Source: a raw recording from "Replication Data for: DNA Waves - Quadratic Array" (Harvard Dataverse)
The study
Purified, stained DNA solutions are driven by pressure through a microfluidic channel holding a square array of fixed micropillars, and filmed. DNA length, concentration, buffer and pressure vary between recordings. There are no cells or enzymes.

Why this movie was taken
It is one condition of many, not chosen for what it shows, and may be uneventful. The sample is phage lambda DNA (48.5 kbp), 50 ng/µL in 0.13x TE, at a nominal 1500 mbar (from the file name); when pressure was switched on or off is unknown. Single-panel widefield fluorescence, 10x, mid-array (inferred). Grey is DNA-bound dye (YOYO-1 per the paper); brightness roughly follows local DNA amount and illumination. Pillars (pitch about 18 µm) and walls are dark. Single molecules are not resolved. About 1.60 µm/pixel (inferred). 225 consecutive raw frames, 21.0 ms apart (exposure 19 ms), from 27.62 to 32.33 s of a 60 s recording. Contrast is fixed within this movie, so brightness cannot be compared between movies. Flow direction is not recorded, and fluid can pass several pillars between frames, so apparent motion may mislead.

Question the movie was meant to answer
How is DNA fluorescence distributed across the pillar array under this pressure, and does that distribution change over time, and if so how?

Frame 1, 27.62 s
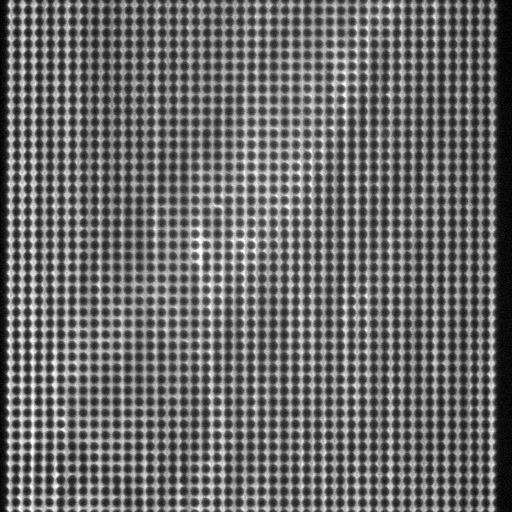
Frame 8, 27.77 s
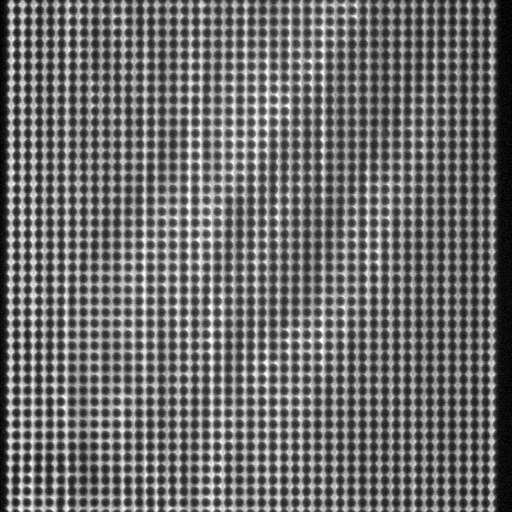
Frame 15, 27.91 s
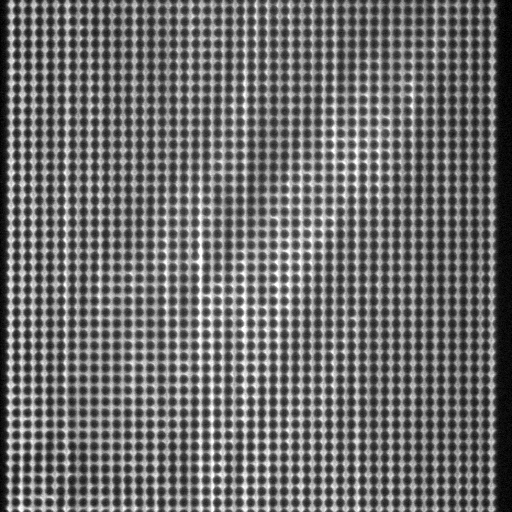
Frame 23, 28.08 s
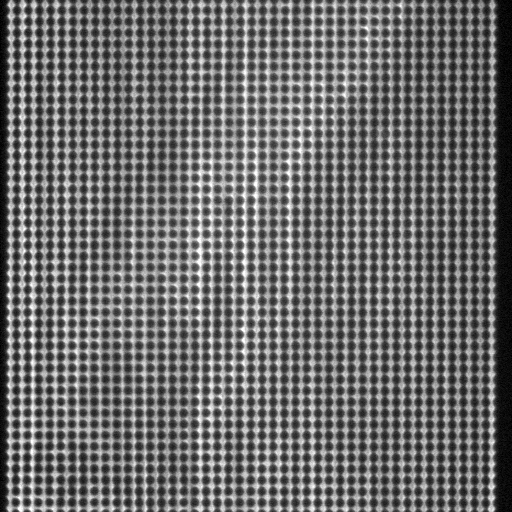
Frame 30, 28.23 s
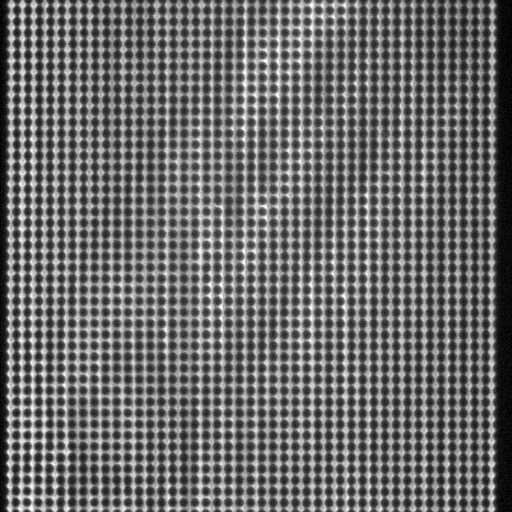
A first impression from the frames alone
DNA waves crawl at about a tenth of the speed of DNA streaming through the lanes. Seen: bands drift sideways at about 0.6-0.8 mm/s, and in the kymograph brightening starts at the upstream end of the sampled column and reaches the downstream end about 0.1-0.2 s later, as after 27.95 and 28.4 s. Earlier notes measured lane fluctuations at roughly 10-12 mm/s in one sense. Inference: DNA passes through the band, so the band is a travelling flow state that gathers and releases molecules, like a traffic jam, not a rich patch being carried. What sets the slow speed is not explained; coil relaxation, vortex filling and the spread of stress from pore to pore are candidates.

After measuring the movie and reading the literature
DNA bands travel slower than streaming DNA
In DNA solution pushed through a forest of tiny pillars, bright slanted bands move along the channel about seven to nine times slower than brightness streaks shooting along the lanes, and they brighten most in the sheltered gaps between pillars, which suggests but does not prove that DNA passes through them.

No tracer, high-speed or no-wave control exists here, so why the bands are slow is untested. What can be measured is that two motions coexist. At 1500 mbar, slanted bright bands move 0.80 mm/s normal to the front and 1.51 mm/s along the lanes. Fine streaks run along single lanes in the same sense at 10-13 mm/s by two estimators. Their displacement grows over successive frames, the reverse direction and a band-only control are flat, and injected streaks are recovered. Aliasing is unlikely.

The quoted ratio needs correcting: in the same direction, bands are about seven to nine times slower (6.7-8.5). A tenth compares different directions. The claim is also local. All 6 of 6 strong-band grid sites give 1.22-1.70 mm/s, whereas many sites outside the bands give 8-13 mm/s by the same method, and over 20 sites wherever placed the median is 3.21. That contrast is itself a check that the method can see both speeds.

Does DNA pass through the bands? Lane correlations persist inside, entering, leaving and crossing bands, positive in 9 of 9 time blocks in 3 of 3 movies. They weaken on leaving and crossing. Bands brighten most in the sheltered gaps between pillars; gap fluctuation exceeds lane fluctuation at 396 of 440 sites. This matches reported DNA accumulation in vortices during waves. Against simple filling from the lane, gaps brighten 12-14 ms before the lane rather than after; sideways band motion explains part of that. A traffic-jam-like front is the best reading, not a demonstrated one.

Central band speed rises as 1.51, 2.06, 3.07 mm/s with nominal pressure, arguing against a fixed relaxation time as sole clock. But these are three single recordings, short pieces of the faster movies are erratic, and lane speed at 3000 mbar is 13.6 or 27.7 mm/s depending on method. A constant ratio is not shown.

Could imaging make this? The 19 ms exposure smears streaks over roughly their own frame-to-frame travel, but injections with that smear return the right speed. Widefield depth summing and gamma 0.8 make gap and lane brightness qualitative. The excerpt is 4.7 s, about eight cycles at 1.69 Hz.

The waves are the source dataset's subject; its paper could not be opened. The nearest paper opened, PMC10893274, describes the waves and vortex shedding without a speed ratio in the passages read. What may be new is only the paired measurement.

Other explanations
1. Bands are carried by local slow fluid. Against: fast streaks persist inside bands, 9 of 9 blocks in 3 of 3 movies. For: no tracers; gap fluid unseen; local flow inside waves is reported to differ in direction from the bulk. About 12%.
2. Lane streaks are a fast elastic or pressure signal, so wave is compared with wave. For: fast decorrelation; mm/s elastic waves are known; lane estimators disagree two-fold at 3000 mbar, which single-speed injected streaks do not reproduce. Against: a related pillar device reports 34 mm/s mean flow at 3 bar (different geometry). About 20%.
3. Aliasing or filter artefact. Against: displacement grows over lags, flat reverse and band-only controls, injections recovered. About 3%.
4. Coil relaxation alone sets band speed. Against: speed rises with nominal pressure, in three single recordings. About 5%.
5. Stress passing pore to pore: neither shown nor excluded, and compatible with the best reading.

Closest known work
Nearest: PMC10893274 (opened in passages). Same group, quadratic arrays, 400 ug/mL DNA: waves of high DNA concentration, vortex accumulation and shedding, kymographs scaled so flow velocity times time span is equal. No wave-to-flow speed ratio in the passages read. Left as possibly new: only the numbers, i.e. two speeds measured together and their ratio.
PMC10603618 (opened in passages): triangular pillars; waves go with abrupt DNA accumulation in vortices; wave angle suggested to reflect axial flow balanced against lateral build-up. No ratio in passages read.
PMC6368571 (opened in passages): elastic wave speed between two obstacles by cross-correlation; cites simulated filament patterns moving at about half the mean flow. Same idea, different geometry and ratio.
PMC9611613 (opened in passages): DNA sorting arrays, concentration pulsing, up to 34 mm/s; no band speed found.

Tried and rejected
Mild lane filtering let band residue win at 2000 and 3000 mbar (2.4 mm/s); stronger band removal used instead with a band-only control. Whole-frame 2D correlation peaks rejected, since a slanted front slides along itself. Gap-versus-lane timing tried as a test of gap filling: it came out with gaps leading and is confounded by band motion. Constant ratio with pressure not established: lag-1 and delay estimators disagree. A field-wide slow speed was rejected. Thirds and fifths gave outliers at 2000 and 3000 mbar. Column-group lane speeds are coarse and left uninterpreted.

